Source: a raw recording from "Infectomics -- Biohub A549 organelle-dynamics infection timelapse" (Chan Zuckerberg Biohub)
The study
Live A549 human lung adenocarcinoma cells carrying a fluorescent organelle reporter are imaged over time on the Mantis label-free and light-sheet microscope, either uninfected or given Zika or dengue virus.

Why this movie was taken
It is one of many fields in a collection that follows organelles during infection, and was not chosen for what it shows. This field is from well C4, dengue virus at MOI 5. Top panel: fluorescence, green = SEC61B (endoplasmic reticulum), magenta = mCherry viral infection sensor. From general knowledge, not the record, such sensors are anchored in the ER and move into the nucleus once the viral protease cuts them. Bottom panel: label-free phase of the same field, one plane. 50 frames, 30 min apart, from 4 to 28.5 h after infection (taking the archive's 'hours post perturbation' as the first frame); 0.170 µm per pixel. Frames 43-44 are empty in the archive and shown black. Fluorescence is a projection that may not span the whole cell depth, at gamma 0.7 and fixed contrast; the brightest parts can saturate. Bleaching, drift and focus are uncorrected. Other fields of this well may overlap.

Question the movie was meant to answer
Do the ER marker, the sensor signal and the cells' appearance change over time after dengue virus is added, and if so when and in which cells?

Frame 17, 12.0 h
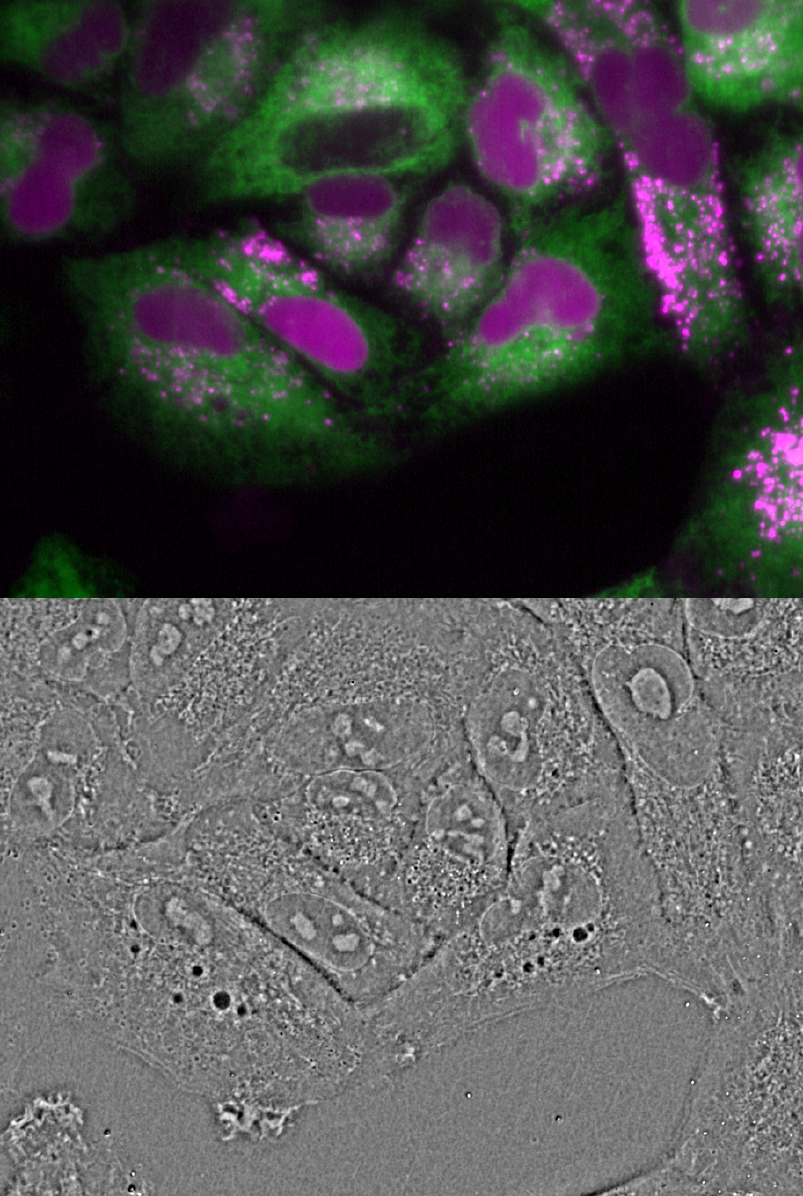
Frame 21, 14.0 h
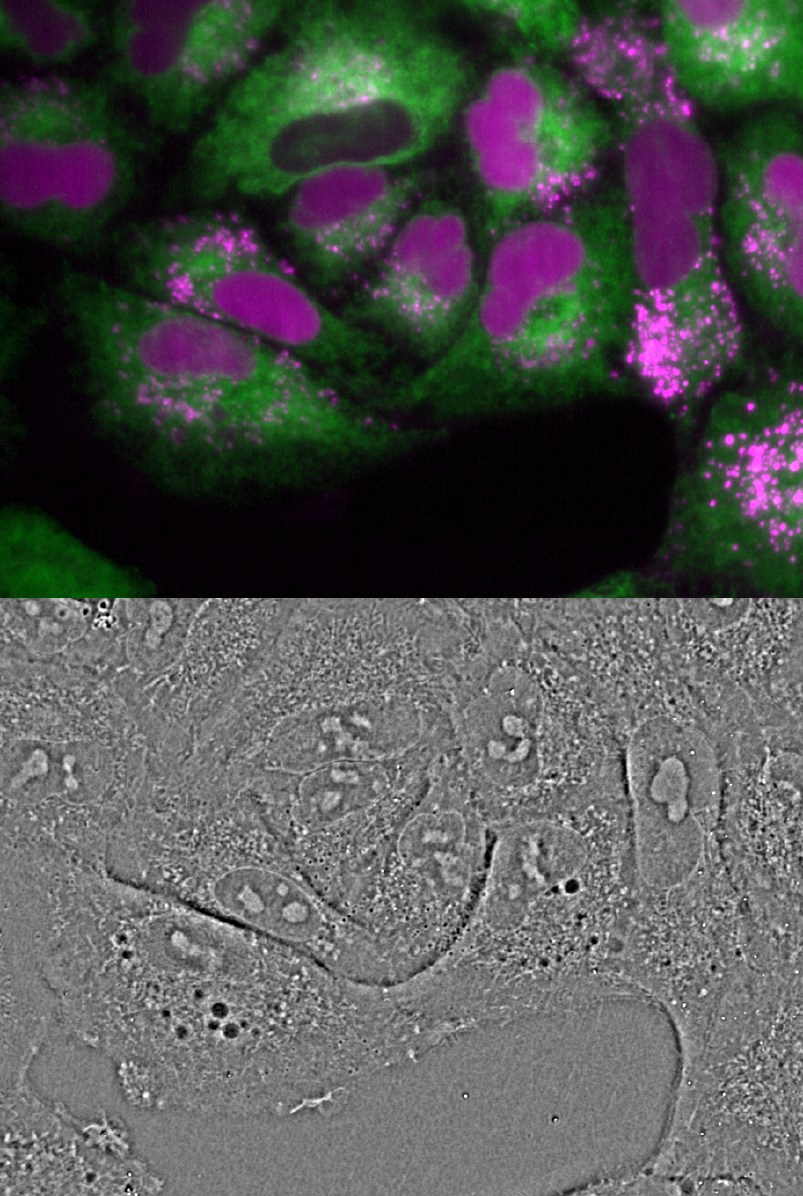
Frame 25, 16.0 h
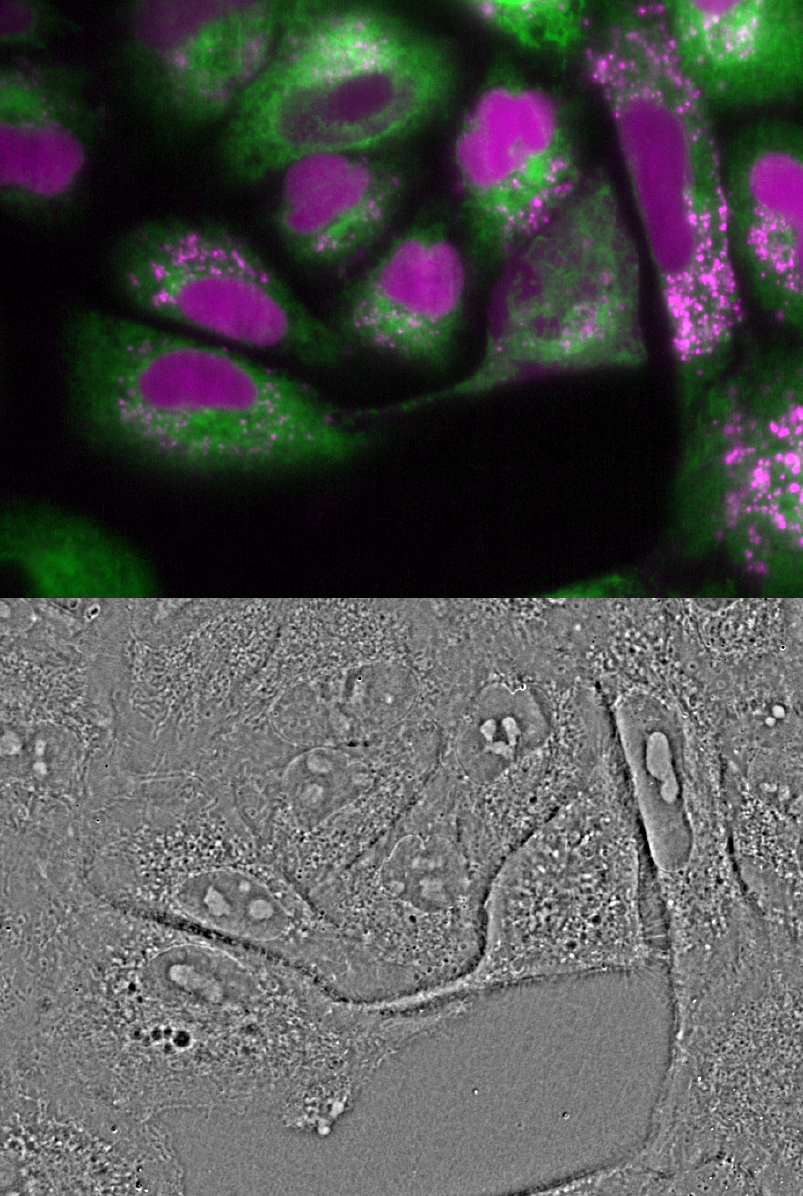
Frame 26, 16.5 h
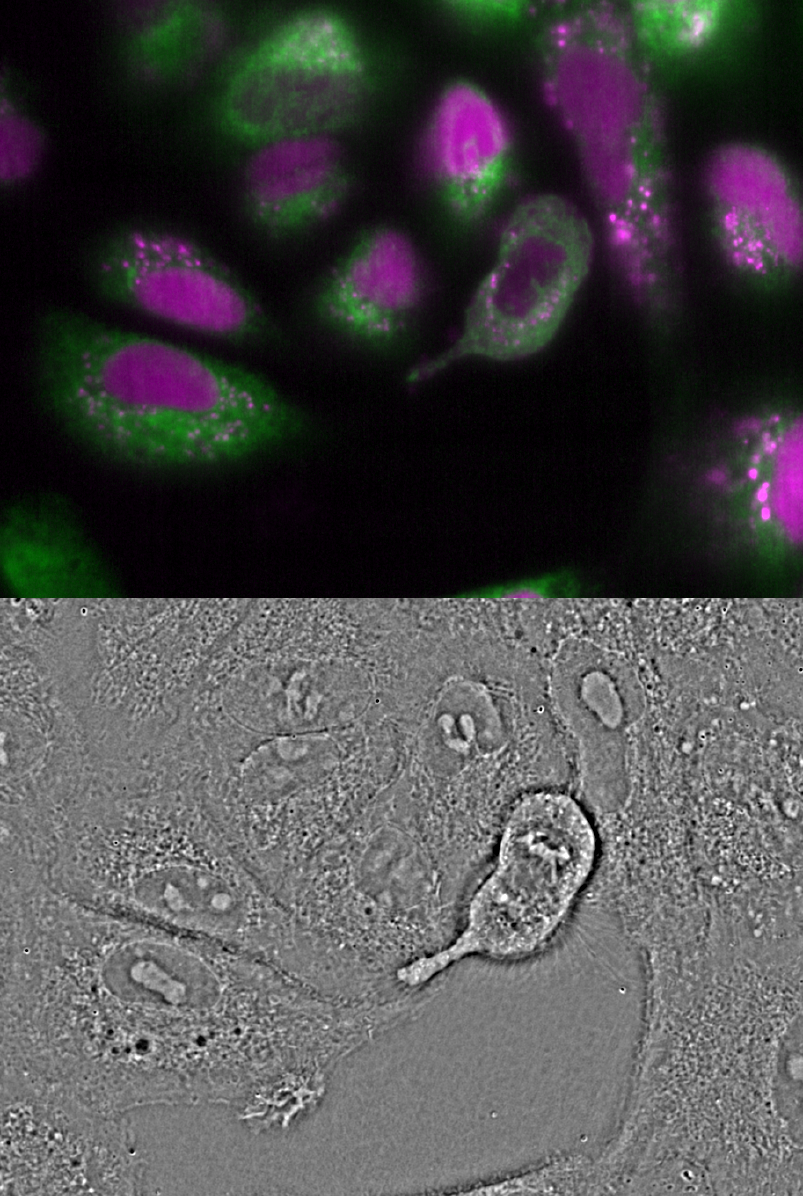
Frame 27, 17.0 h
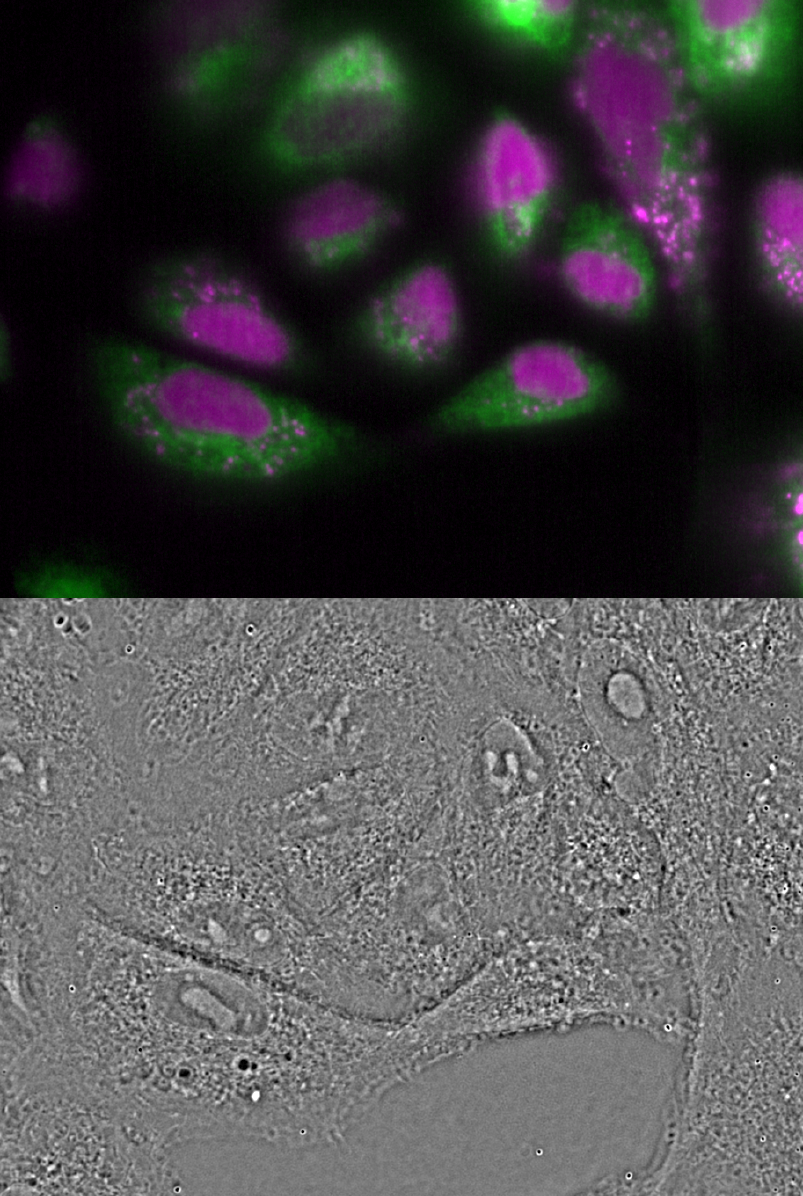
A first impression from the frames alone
One cell releases its sensor about eight hours after the earliest responders, and its daughters stay dimmest. Seen: this nucleus stays dark until about 13-14 h, while nuclei within one or two cell widths fill from 5-10 h. It more than doubles by 18 h, and both daughters remain the dimmest tracked nuclei to 28.5 h. Its cytoplasm carried as much sensor as its neighbours', so low supply is an unlikely reason. Its daughters also stayed dim after nuclear envelope breakdown, so mitosis alone does not load nuclei here. Established: at MOI 5 nearly every cell should receive virus if particles distribute at random. Inference: later entry, second-round infection, slow replication or partial antiviral restriction could each produce a delayed, shallow rise. The slope after onset would separate late infection (normal slope) from restriction (shallow slope).

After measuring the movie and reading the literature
A late-responding infected cell with two dim daughters
In a dish given dengue virus, one cell switched on its infection sensor about 6 to 9 hours after the first cells and its two daughters stayed the faintest, which is the slow end of a spread seen among cells, for a reason that this movie cannot show.

The cause of this delay is untested: separating late entry from restricted infection needs viral antigen, particle number or an interferon marker, none of which the movie holds.

What is seen is solid. The cells carry a sensor that the viral protease frees to enter the nucleus. One large upper cell of nine founder lineages stays flat at 0.057-0.067 from 4 to 12 h, begins to rise near 13 h and reaches about 0.15 at 18 h. Its two daughters are the two dimmest of nine nuclei in 11 of 12 usable frames (medians 0.20 and 0.24; the next is 0.30, the rest 0.43-0.60). One nucleus tracked in each of two uninfected fields does not rise.

The reader asked whether onset and slope fall within the normal spread. Onset is at the extreme: 14.5 h to reach 20% of the final rise, against 8-11.5 h for the other eight lineages here and at most 12.9 h for ten lineages timed in two other fields of the well. The series is graded rather than split, with an edge cell at 14 h by an absolute threshold. Slope relative to the lineage's own final level is inside the others' range (0.18-0.24 against 0.11-0.33 per hour), although later lineages tend to be shallower (Spearman -0.60, p=0.09, n=9). Together these favour the tail of ordinary asynchrony, without excluding mild restriction.

Why the daughters stay dim is open. The cytoplasmic sensor runs down from about 0.35 to 0.04-0.09, and the daughters' summed sensor is about equal to the mother's early total, while two other lineages gained 1.4- and 1.7-fold. That would fit limited sensor. Against it, early supply does not predict final nuclear level across lineages, the daughters' nucleus-to-cytoplasm ratios are at the low end, and one daughter's cytoplasmic signal climbs again at 27-28.5 h. The projection may miss depth, which could lower absolute levels and totals; it would not easily make a flat eight-hour baseline followed by a rise.

Second-round infection is unlikely, since progeny release in A549 was reported from about 16 h (PMC4697809). Mitosis did not start the rise, which preceded division by about 6 h. Elsewhere in the well, one lineage divided and stayed dim but was not as late, and one late cell had a daughter that filled.

The record contains no results. The nearest paper opened, PMC9640912, uses an almost identical sensor and reports translocation from about 8 h, half-maximum near 14 h on average, per-cell half-times and ER brightening. What is left is one late lineage followed through division: a new case of a known kind.

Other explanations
Slow replication or partial restriction, about 15-20%. For: lowest absolute plateau; low nucleus/cytoplasm ratio; across 9 lineages later onset tends to go with a shallower relative slope (Spearman -0.60, p=0.09). Against: U's own relative slope (0.18-0.24/h) lies inside the others' range (0.11-0.33); strong ER brightening; cytoplasmic sensor mostly lost. Interferon release in A549 reported from about 18 h (PMC4697809), after onset, but basal restriction is untouched by that.
Second-round infection, about 5%. Against: progeny release in A549 reported from about 16 h, after the rise began at about 13 h. That was another reporter virus, so not strictly excluded.
Mitotic leakage, about 5%. Against: rise began about 6 h before division.
Measurement artefact, about 5%: see focus and projection. The projection may not span the cell, so absolute dimness and whole-cell totals could be lowered in flat or tall cells; it is less able to produce an 8 h flat baseline followed by a rise while neighbours in the same planes were already bright. Nuclear size of U is ordinary (154 um2 at 14 h). Gamma was undone and the nuclei measured here were not saturated; bleaching is uncorrected.

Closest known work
Nearest: PMC9640912 (opened): ER-anchored, protease-released nuclear sensor plus ER marker, dengue MOI 10, U2OS. Translocation from about 8 h, half-maximum about 14 h on average, mock flat; Fig. 7D caption says half-maximum times are determined for 23 individual cells; Fig. 8 reports perinuclear ER brightening. Same design and phenomenon. Left as new here: A549, and one late lineage followed through division with both daughters dim, n=1.
PMC4697809 (opened): A549, fluorescent reporter dengue virus, single-cell onset histograms (Fig. 5 caption), heterogeneous infection and interferon response, progeny from about 16 h. Differs: low MOI for the movies, reporter virus rather than protease sensor.
PMC5850402 (opened): A549 with a nuclear-translocating protease reporter at MOI 10, but Zika virus.
PMC5826272 (opened): extreme variation in dengue RNA among cells, replication stated to be unsynchronised; sequencing.
PMC8100109 (abstract only): single-cell poliovirus time-lapse modelling.
PMC7039541 was not in the open collection.

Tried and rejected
Claim that sensor supply sets the dim plateau: lowered to a possibility, because early supply did not predict the final level and nucleus/cytoplasm ratios were at the low end. Claim that another cell started just as late: withdrawn (12.7 h against 14.5 h). Founder count corrected to 9. Single-frame whole-cell ratio 0.8 replaced by the 7-frame median of about 1.0. Absolute threshold alone: mixes level with timing, so relative criteria were added. Nuclear size as cause of lateness: not supported for U (automatic masks leaked for F, some C daughters and one U daughter, so only U's size is used). One track point (Ua, 20.5 h, 0.054) was misplaced and dropped. Frame 26 positions missed nuclei, so it was excluded.

